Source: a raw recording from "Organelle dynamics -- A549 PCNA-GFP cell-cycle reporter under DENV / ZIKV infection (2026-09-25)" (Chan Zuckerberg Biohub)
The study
Live A549 human lung adenocarcinoma cells, endogenously tagged with PCNA-GFP, were left uninfected or infected with Dengue or Zika virus at MOI 5 (70,000 cells seeded per well) and imaged in 3D on the mantis label-free and light-sheet microscope.

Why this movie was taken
It is one of 33 fields of the uninfected control, collected for comparison with 33 Dengue and 33 Zika fields; it was not chosen for what it shows. Left panel: PCNA-GFP fluorescence (white), a cell-cycle reporter that marks replication foci in S phase. Right panel: label-free phase of the same field, one plane. 91 frames, 30 min apart, from 3 h to 48 h after the other wells were infected; no virus was added here. 0.227 µm per pixel. Fluorescence is a projection that may not span the cells' whole depth, reduced in size, with gamma 0.55 and fixed contrast; the brightest parts can saturate. Bleaching, drift and focus are uncorrected. Nuclear and membrane virtual stains are not shown. Fields of one well can overlap, so they are not independent replicates.

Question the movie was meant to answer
How do PCNA signal, cell-cycle behaviour and cell appearance change over about two days without infection, as a baseline for the infected wells?

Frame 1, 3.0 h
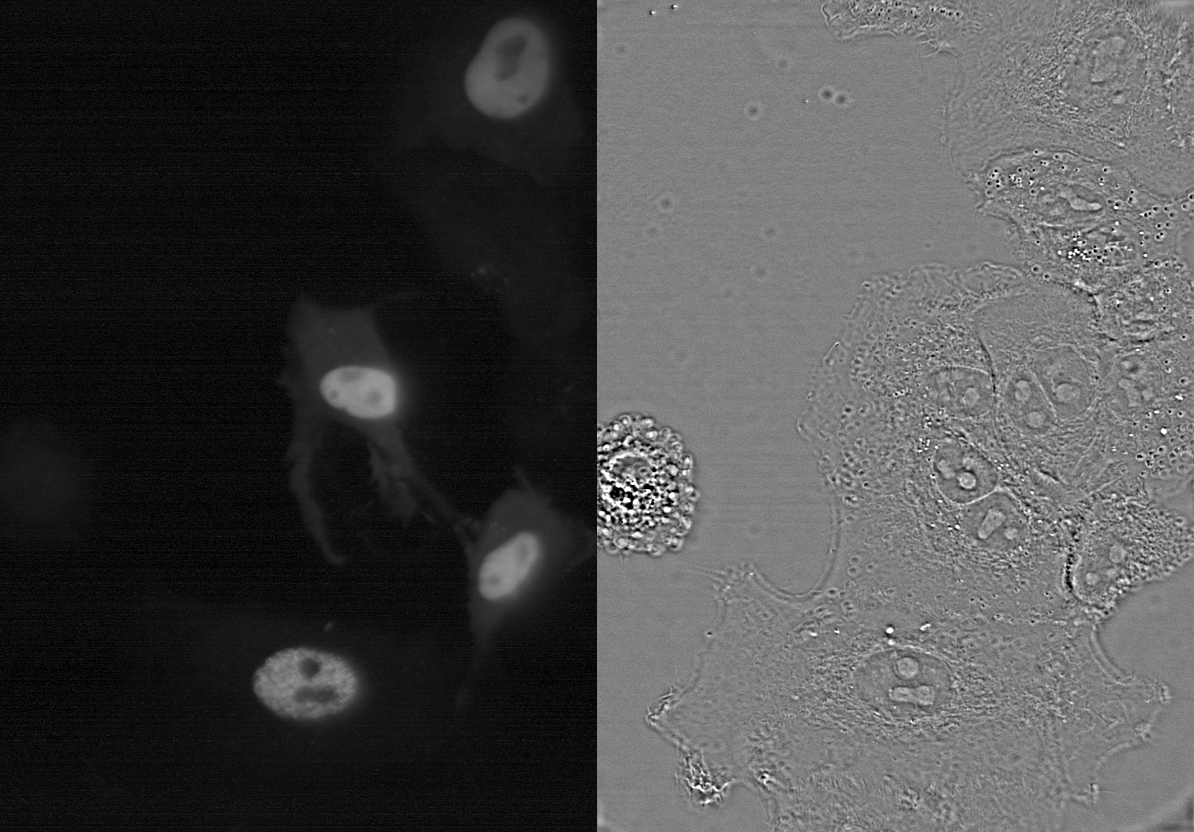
These are A549 lung adenocarcinoma cells, an adherent epithelial line, growing as a loose island with free substrate to spread into. PCNA is the sliding clamp that rings DNA and holds the polymerases at replication forks. From other work, the tagged protein is uniform in the nucleus in G1 and G2, gathers into foci in S that grow larger and brighter toward its end [PMC5464964], and disperses through the cell when the nuclear envelope breaks down at mitosis. With no virus added, the movie will show how these cells cycle, move and die on their own, the baseline for judging Dengue and Zika effects.

At 3 h the cells are out of step with one another. The large, flat cell at the bottom of the island is replicating its DNA: PCNA forms fine grains throughout its nucleus but spares the nucleoli, a pattern typical of early to mid S. Three other nuclei hold smooth PCNA, so they are in G1 or G2, which one frame cannot separate; dilute cytoplasmic PCNA outlines the processes of two of them. Several neighbours have clear nuclei and nucleoli in phase but little PCNA-GFP, probably because they lack the tag or express little, so their cycle stage is unreadable. Apart from the island, one rounded, blebbing cell is packed with vesicles but still appears to hold a nucleus, so it may be stressed or poorly attached, and death is only one possibility.

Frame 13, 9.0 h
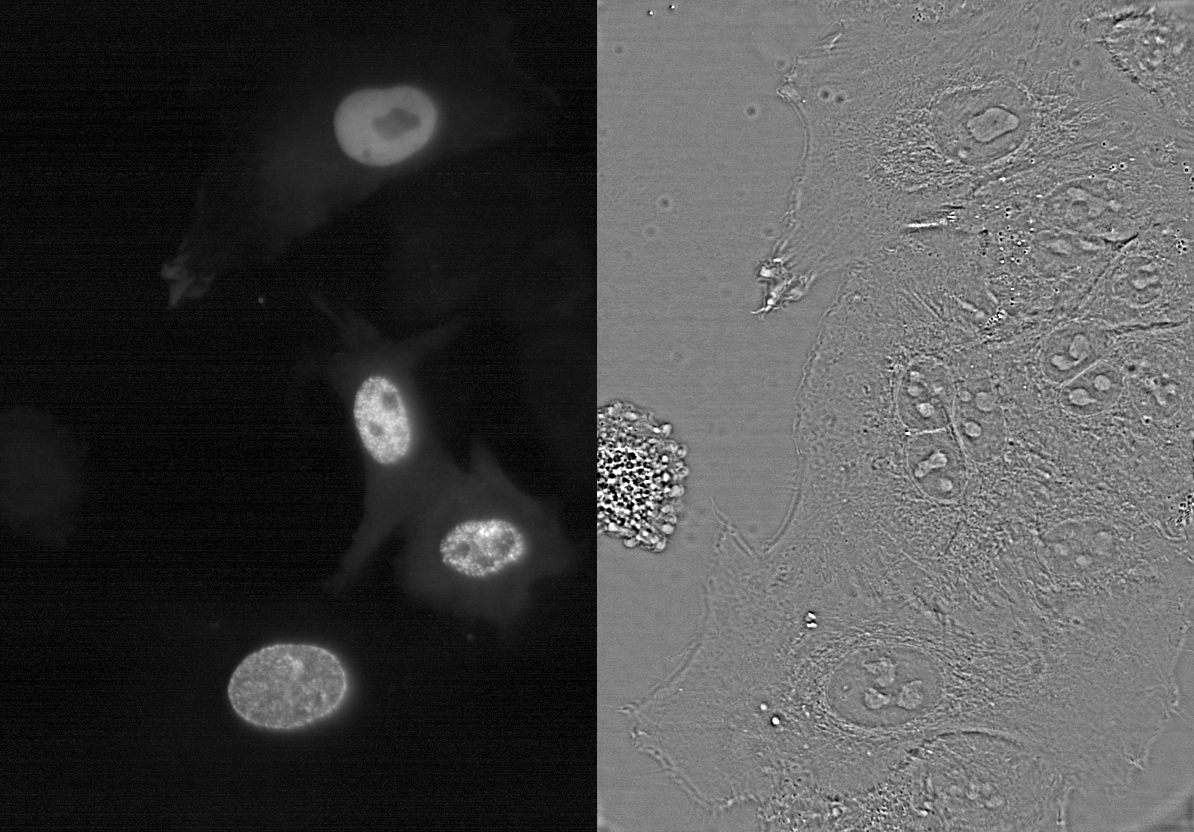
Two of the smooth nuclei have now entered S phase, which settles that they were in G1 at 3 h. In the central cell, PCNA is still almost diffuse at 4 h and packed into bright foci by 4.5 h. Its lower neighbour makes the same switch between 8 and 8.5 h. So abrupt a change fits clamps being loaded onto DNA as many origins fire, drawing largely on PCNA already present. The central cell's foci then become finer and more even, probably as more forks start and spread out.

The large lower cell is further along: its PCNA now lines the nuclear rim and gathers over a nucleolus still visible in phase. This suggests mid-S replication of peripheral and perinucleolar heterochromatin. Its nucleus has also enlarged in area by about half, and it has been replicating for at least 6 h.

Two PCNA-poor cells cut by the edge of the field, at the upper right corner and the lower edge, pull in at 6.5 and 7 h, the lower one on long retraction fibres. Blebbing, re-flattening cells take their places by 8–9 h, so both probably divide.

The upper cell keeps diffuse PCNA, so G1 or G2 remains open, while it spreads into free substrate and helps close the island's gap. The blebbed cell stays rounded and detached from the island.

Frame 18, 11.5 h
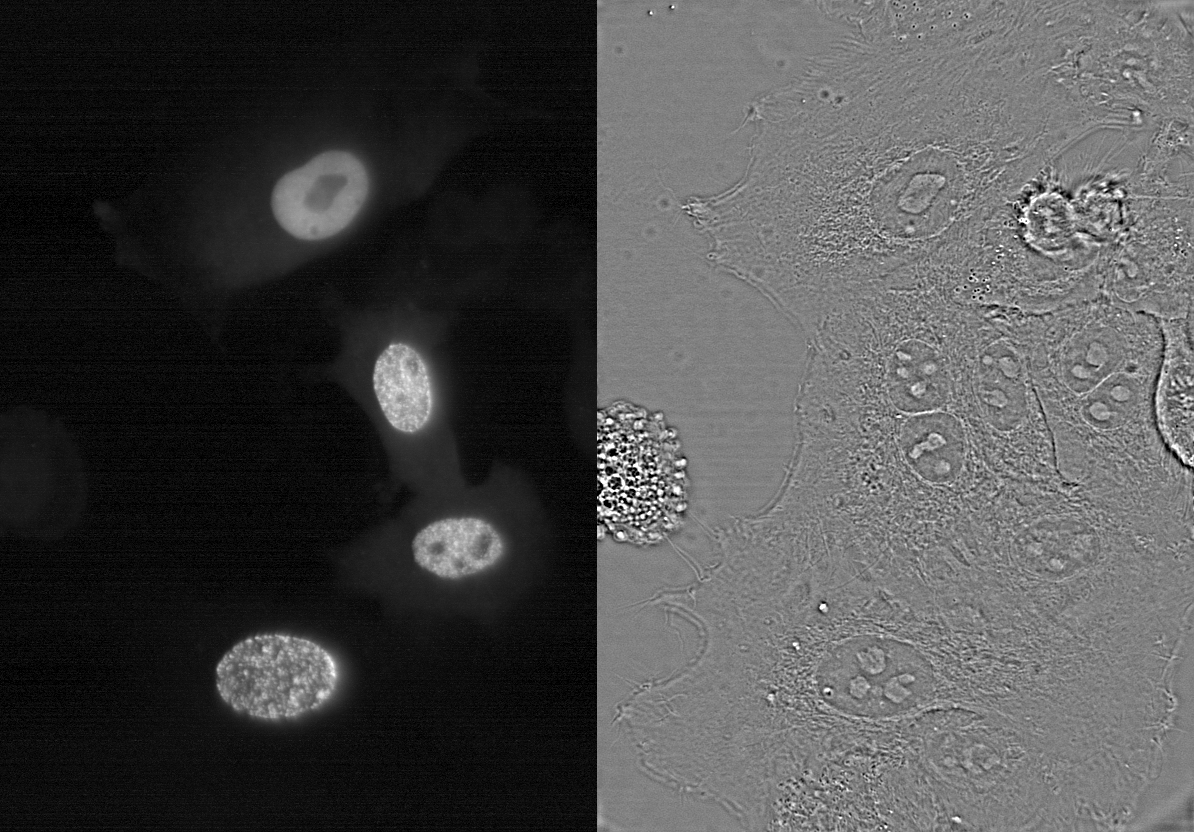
The large lower cell has moved into late S. Its PCNA leaves the rim-and-nucleolus pattern and, from 10.5 h on, condenses into coarse, separate foci with dark gaps between them. This probably means most euchromatin is copied and clusters of forks are finishing late-replicating heterochromatin, after at least 8.5 h of S phase. The central cell and its lower neighbour stay in S, and the neighbour's coarse bright foci spread into a finer, more even grain, as the central cell's did earlier.

One upper-right cell with little PCNA-GFP is probably dividing. Its nucleus becomes hard to see in phase at 11 h, and by 11.5 h two joined, rounded bodies with blebbing edges lie there, trailing thin fibres. That suits fast mitosis and cytokinesis, but apoptotic blebbing could look similar until the pair re-flattens or not. A second PCNA-poor cell, at the right edge, has rounded up by 11.5 h and is probably entering mitosis too.

The upper cell keeps diffuse PCNA while ruffling strongly at its free edge around 9.5–10 h, and its nucleus follows outward.

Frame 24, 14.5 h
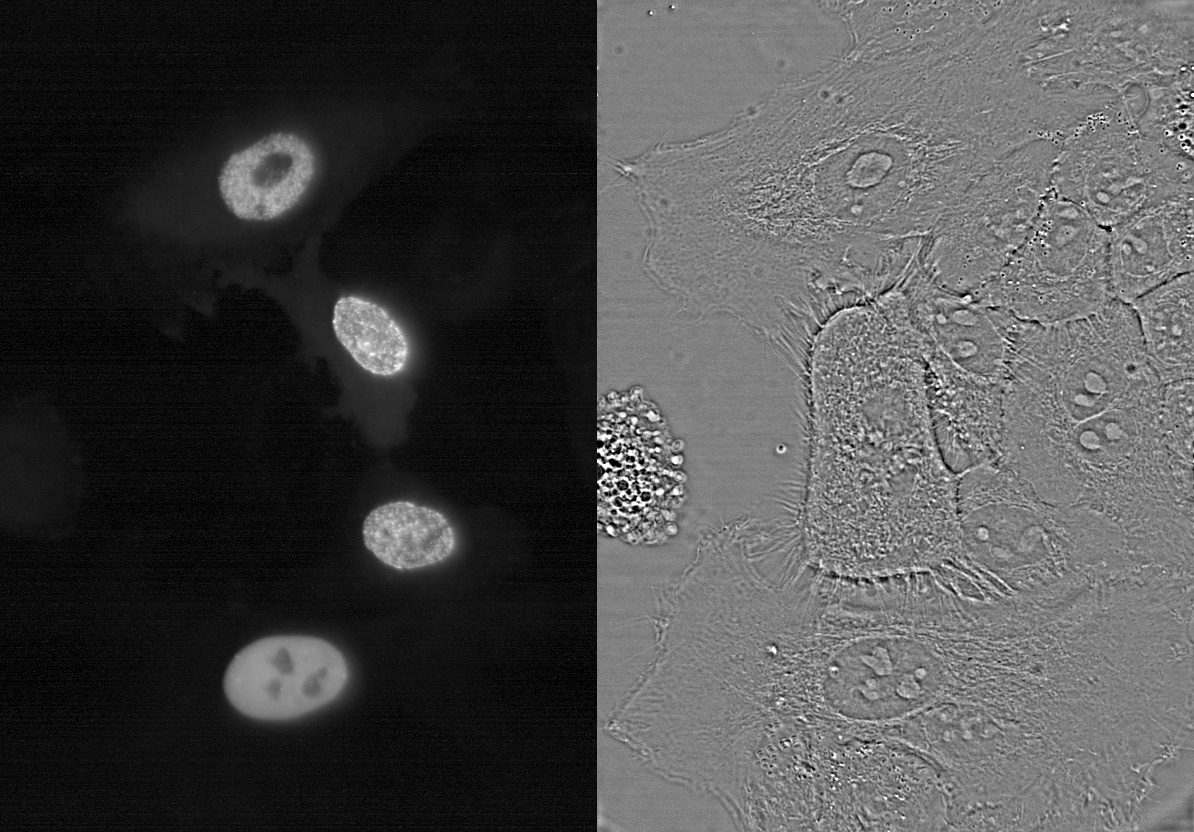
The large lower cell finishes replicating its DNA and enters G2. Its PCNA condenses into bright, well-separated foci by 12.5 h, only a few remain at 13 h, and by 13.5 h it is smooth around dark nucleoli except for pinpoint foci at the rim and nucleoli, which fade by about 14.5 h. Clamps have probably been unloaded as the last forks terminated. S phase therefore lasted at least 10 h, since it was already under way at 3 h.

The upper cell starts S as this one ends: faint foci appear at 12 h and are distinct by 12.5 h, so its long diffuse phase was G1. The central cell, about 10 h into S, now concentrates PCNA along its nuclear rim, suggesting mid-S heterochromatin replication.

The blebbing pair flattens from 12 h into adjoining cells, supporting division rather than apoptosis. The rounded cell at the right edge also divides, becoming two rounded bodies at 12 h that flatten over the next hour.

Between 14 and 14.5 h, an apparently binucleate PCNA-poor cell at the island's free edge contracts into a thick block, leaving retraction fibres anchored around it. Its nuclei become indistinct, so it is probably rounding for mitosis, though contraction before death is possible.

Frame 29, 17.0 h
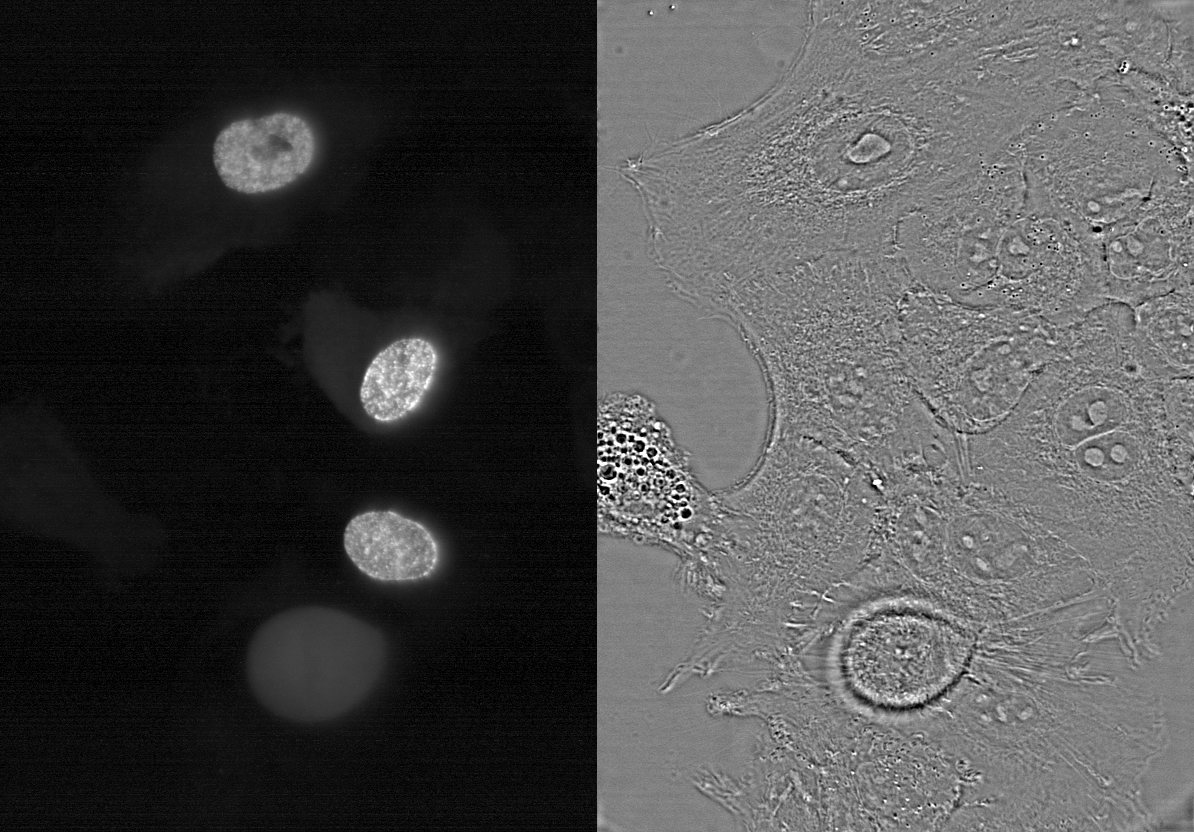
The large lower cell leaves G2 and enters mitosis, about 3 h after it finished replication. At 16.5 h its nucleoli fade in the PCNA signal and its nucleus shrinks and dents, suggesting late prophase. By 17 h it has rounded up on retraction fibres and PCNA fills it dimly, so the nuclear envelope has broken down and diluted the nuclear pool.

The contracted PCNA-poor cell does divide. It is smallest at 15 h, then by 15.5 h new borders split it, and it re-flattens with apparently three nuclei in its place. A binucleate cell with extra centrosomes could divide in three this way, but phase alone cannot prove it.

The detached, blebbed cell now looks viable: it puts out a spreading lamella that touches the island, though it remains full of vesicles or vacuoles.

The central cell's PCNA stays at the rim and in coarser foci, about 12.5 h into S. Its lower neighbour now shows a rim too, suggesting mid S. The upper cell is still replicating.

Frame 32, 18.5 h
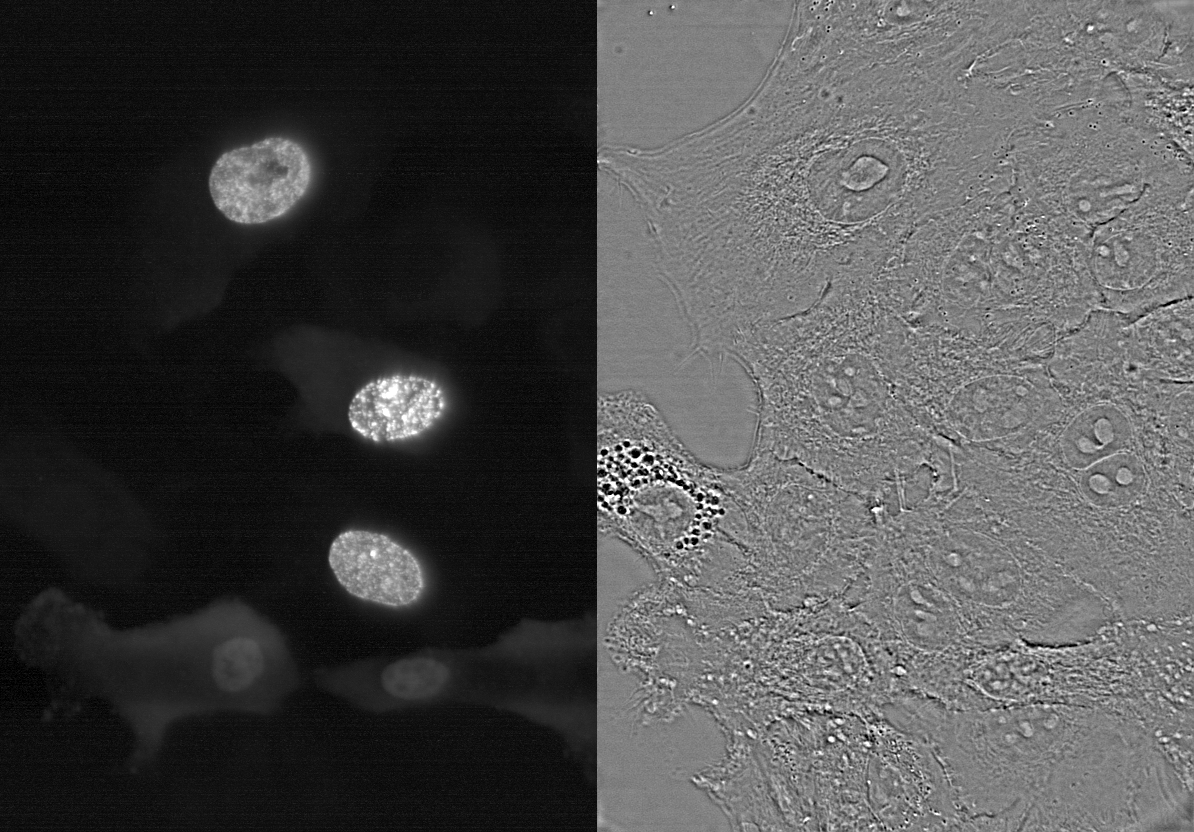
The large lower cell completes mitosis and its two daughters enter G1. At 17.5 h it has cleaved into two bodies with faint nuclei already forming, so envelope breakdown to cleavage took under an hour. The daughters respread along the substrate in opposite directions, reaching out broad, ruffling processes by 18–18.5 h while their inner ends taper. Their small nuclei grow clearer as PCNA begins to exceed the cytoplasmic signal, probably by import through the rebuilt envelope. Much PCNA remains cytoplasmic, and no replication foci are visible.

The central cell, about 14 h into S, moves into a late-S pattern: its PCNA gathers into coarser, brighter foci, including a large interior cluster, while some rim foci persist. Its lower neighbour keeps a finer grain with a rim and a few brighter spots, fitting mid S; the upper cell is still replicating.

The vacuolated cell flattens further, revealing an intact nucleus among its vesicles, which strengthens the case that it is viable.

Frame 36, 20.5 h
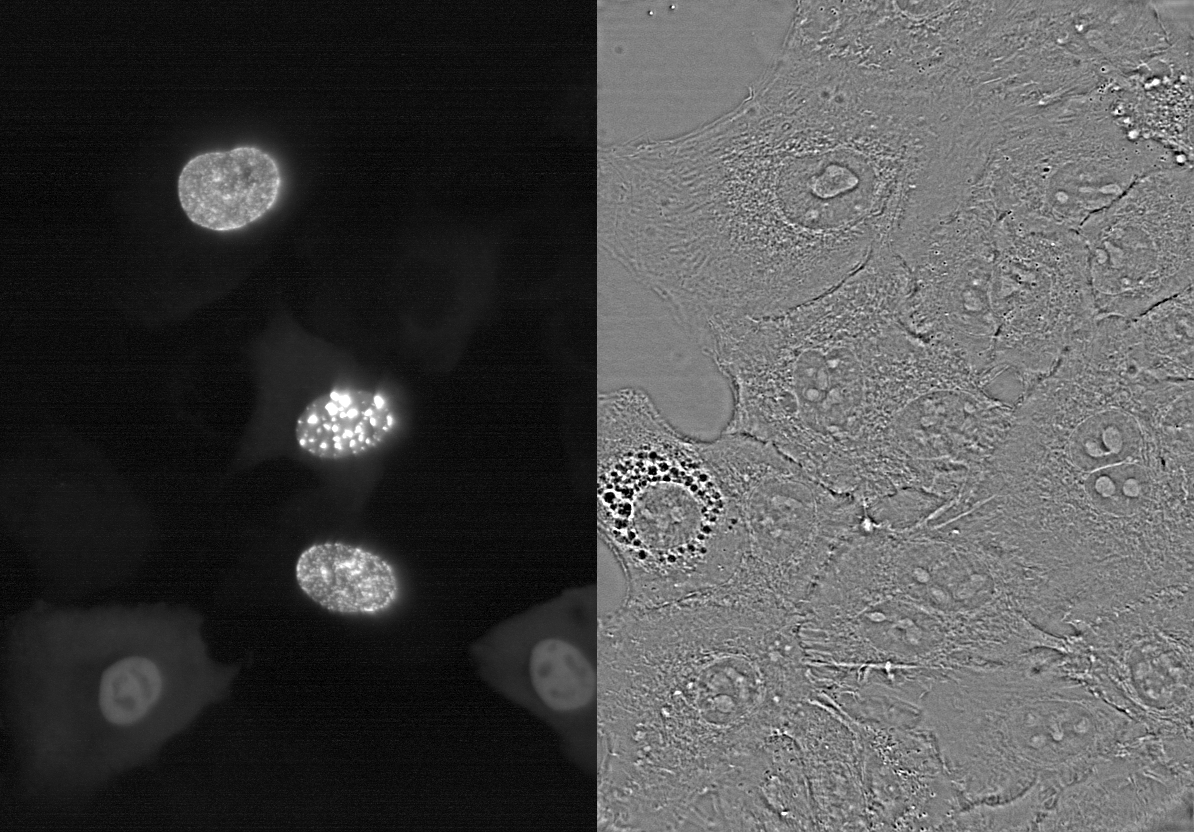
The central cell is nearing the end of S phase. Its PCNA merges from many small foci at 18.5 h into a few large, isolated clusters by 20.5 h, and the rim thins out. This suggests clamps now remain mainly at the last-replicating heterochromatin, about 16 h after S began, though no G2 smoothing is visible yet. The lower neighbour, about 12 h in, gains a beaded rim and coarser interior foci, close to the central cell's pattern at a similar age. The upper cell, about 8.5 h in, develops a distinct rim, suggesting mid S. All three thus follow a similar order and pace.

The daughters remain in G1. Their nuclei enlarge and brighten without foci as PCNA concentrates inside, probably by continued import plus synthesis. They crawl apart, joined at 19.5–20 h by a taut strand with a small central body, probably the intercellular bridge and its midbody. At 20.5 h the half leading to the departing daughter has faded almost from view, so the bridge may be stretched thin or cut, and phase in one plane cannot show which.

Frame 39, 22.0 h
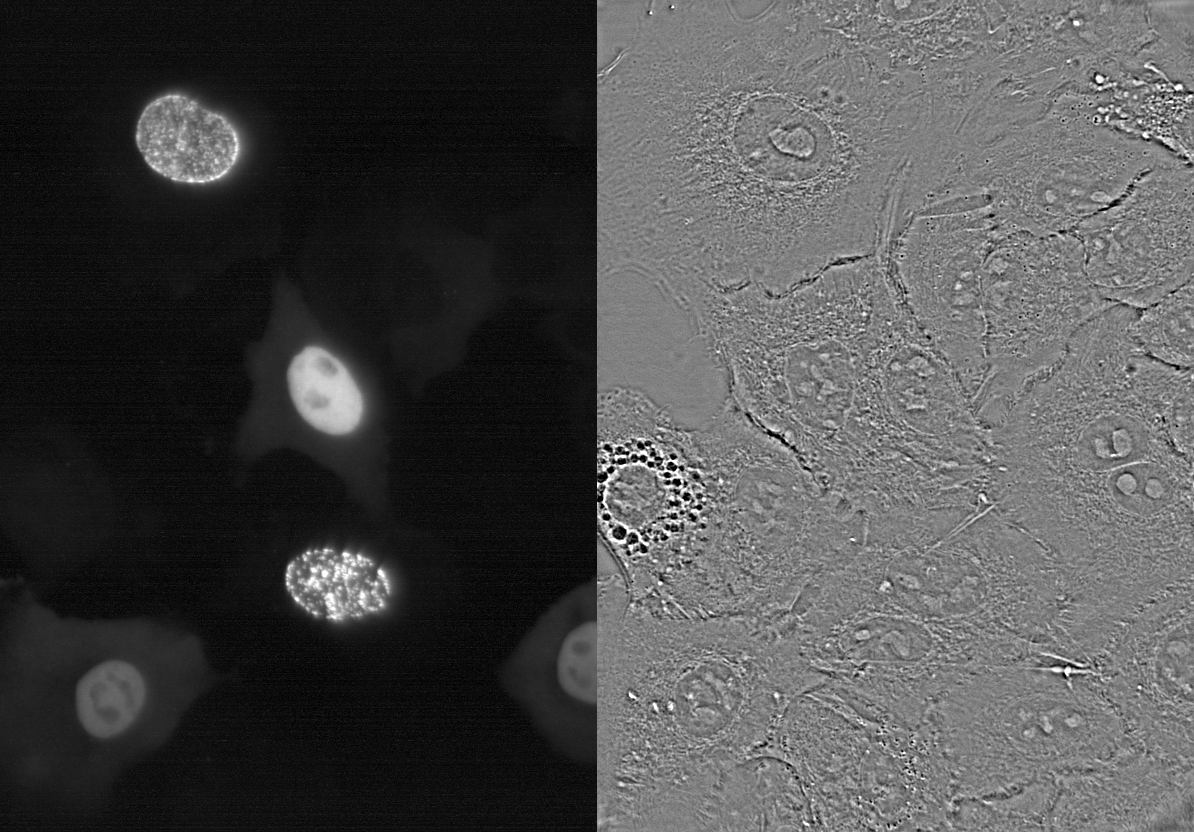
The central cell completes replication and enters G2. Its many bright late-S foci at 20.5 h are gone by 21 h, leaving smooth PCNA with dark nucleoli, so the last forks probably terminate and clamps unload within 30 min. S phase therefore lasted about 16.5 h. Its nucleus then turns roughly a quarter-turn by 22 h, its nucleoli turning with it, probably driven by cytoskeletal forces.

The lower neighbour, about 13.5 h into S, now gathers PCNA into coarser, brighter foci, fitting late S. The upper cell, about 10 h in, sharpens its beaded rim and interior spots, supporting mid S, while its nucleus shifts outward as a thin, ruffling lamella covers the free substrate at the island's upper edge.

The daughters stay in G1 and keep moving apart. Between 20.5 and 21 h the presumed midbody jumps about 40 µm to lie beside the departing daughter, much farther than either cell moves, which suggests the bridge was cut or gave way on the other daughter's side. A thin thread still leads back toward that daughter, so complete separation cannot be dated.

